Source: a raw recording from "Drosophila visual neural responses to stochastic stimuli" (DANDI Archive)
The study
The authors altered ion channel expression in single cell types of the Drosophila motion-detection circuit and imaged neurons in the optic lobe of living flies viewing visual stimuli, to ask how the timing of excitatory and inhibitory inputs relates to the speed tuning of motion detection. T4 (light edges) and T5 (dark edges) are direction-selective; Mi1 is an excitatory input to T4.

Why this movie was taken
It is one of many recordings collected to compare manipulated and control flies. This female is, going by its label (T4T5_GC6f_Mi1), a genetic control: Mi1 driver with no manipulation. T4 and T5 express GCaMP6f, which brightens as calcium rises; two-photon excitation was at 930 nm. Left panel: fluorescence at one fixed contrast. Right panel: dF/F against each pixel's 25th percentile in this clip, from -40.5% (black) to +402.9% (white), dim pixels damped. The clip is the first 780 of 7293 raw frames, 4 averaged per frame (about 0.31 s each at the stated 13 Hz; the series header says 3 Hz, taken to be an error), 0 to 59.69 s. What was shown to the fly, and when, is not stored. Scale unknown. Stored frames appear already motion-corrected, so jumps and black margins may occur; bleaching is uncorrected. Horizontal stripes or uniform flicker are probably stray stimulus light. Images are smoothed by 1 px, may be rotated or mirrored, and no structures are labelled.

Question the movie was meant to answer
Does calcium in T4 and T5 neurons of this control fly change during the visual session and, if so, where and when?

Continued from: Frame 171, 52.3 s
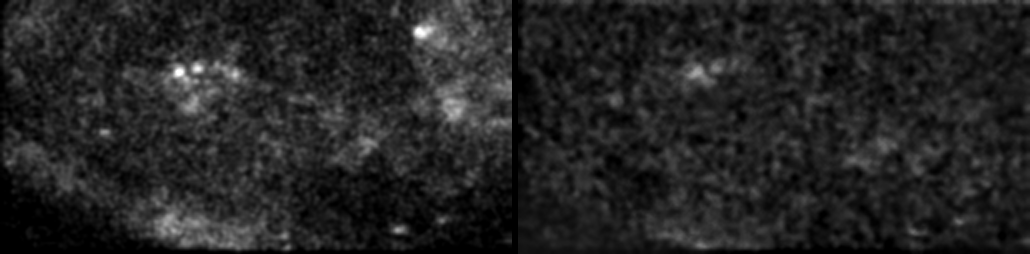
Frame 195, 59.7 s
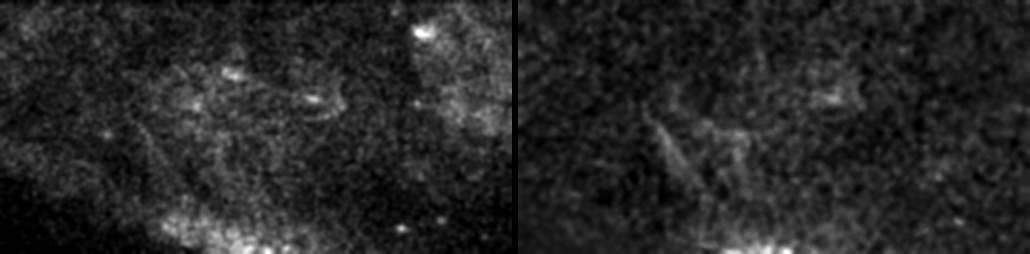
T4 and T5 neurons end one bout, rest for about two seconds, and then repeat an earlier response almost exactly as the clip closes. The central cluster keeps its calcium raised through 54.8 s, strongest at 53.5 to 53.8 s, is barely above baseline at 56.0 s, and is quiet at 57.2 and 58.5 s. That again outlasts GCaMP6f decay, so its drive was probably sustained or repeated.

A chain of deep neurites and a far fibre begin to brighten at 58.8 s, the intense deep spot and its bent fibre flare at 59.1 s, the patch spreads through the central neuropil at 59.4 s, and by 59.7 s calcium is high at the landmark's end of the margin and in straight and branched neurites pointing toward it. The same structures lit up in the same order, one frame apart, at 10.8 to 11.7 s, 48.0 s earlier. Chance activity is unlikely to repeat so closely, so the cells are probably following a stimulus shown twice. The near-end margin response of 9.2 to 10.5 s has no counterpart at 57.2 to 58.5 s, so it probably was not part of that stimulus response.

Over the minute, then, calcium changes repeatedly, in local groups separated by quiet periods, and one sequence recurs. Without the stimulus record, direction tuning and T4 versus T5 identity remain open.

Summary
T4 and T5 neurons compute motion by comparing inputs from neighbouring points of the eye. Excitation depolarises them, calcium enters, and GCaMP6f brightens. In other work, Mi1 is a cholinergic input to T4 [PMC7069908], and T4 axons run from medulla to lobula plate without crossing, so columns keep their order [PMC6797552].

Here the cells began near rest, with only weak local changes before about 9 s. After a separate response at the margin's near end (9.2 to 10.5 s), activity swept from the landmark's side through far fibres and deep neurites (10.8 to 11.4 s), the central cluster (12.0 s) and along the margin to its near end (11.7 to 12.9 s). At 23.1 to 24.0 s it passed again from deep neurites to cluster and margin, now with little margin response.

The strongest bout, beginning at 32 s, swept the opposite way from 33.2 to 35.4 s: fan and near margin, then cluster, deep neurites and far fibre. At 46.2 to 47.1 s activity crossed the cluster and deep neurites in that direction, again with little margin response. From 58.8 s the first sweep recurred, 48.0 s after its first appearance. Slower local activity came between sweeps (14.2 to 18 s, 24 to 28 s, 38.8 to 43 s, 47 to 55 s).

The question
Yes, calcium changes clearly: in the margin (12.6 s), in fan, cluster and margin (33.5 s), in deep neurites and far fibre (34.8 s), and in the recurring first sweep (59.1 s), compared with rest at 8.3 and 31.1 s. The sweeps are about 10 to 13 s apart. Two other Mi1 control flies show bouts at about the same clip times (11 to 14, 23 to 24, 33 to 35, 46 to 47 and from 59 s), so these are very probably visual responses. Raw fluorescence and dF/F agree, and the changes differ between places, so uniform stray light cannot explain them. Diffuse light in tissue-free corners rises around the first and third sweeps and falls around the second and fourth in this fly and another control; if it comes from the screen, light and dark edges probably alternated. Stimulus identity, direction and speed tuning, and T4 versus T5 identity are not recorded, and this is only about the first tenth of the recording.

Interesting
1. Margin, thin fibres and deep neurites ran in one order at 10.8 to 12.9 s and in reverse at 33.5 to 35.1 s. Edges moving in opposite directions over matching retinotopic maps would do this; whether the compartments belong to the same cells is unknown. Confidence in the order is high. Sparse labelling with edges of known direction and speed would test the connections.

2. The margin responded at least three times more strongly in the first and third sweeps than in the second and fourth, while deep neurites responded in all. The margin could be T4 dendrites in the medulla, driven by light edges, with T5 neurites contributing to the deep responses in the other sweeps. Confidence is moderate; T4-only and T5-only drivers with single-contrast edges would settle it.

3. Some cells outlasted the sweeps: one margin stretch lingered at 13.5 to 15.1 s and 35 to 38 s and was active again at 38.8 to 43 s, and the cluster stayed active for four to five seconds after the second sweep and about eight after the fourth. Sustained input, slow calcium clearance or activity unrelated to the stimulus could explain this. Confidence is low, since at least one other control was quiet between sweeps; stimulus-aligned repeats would help.

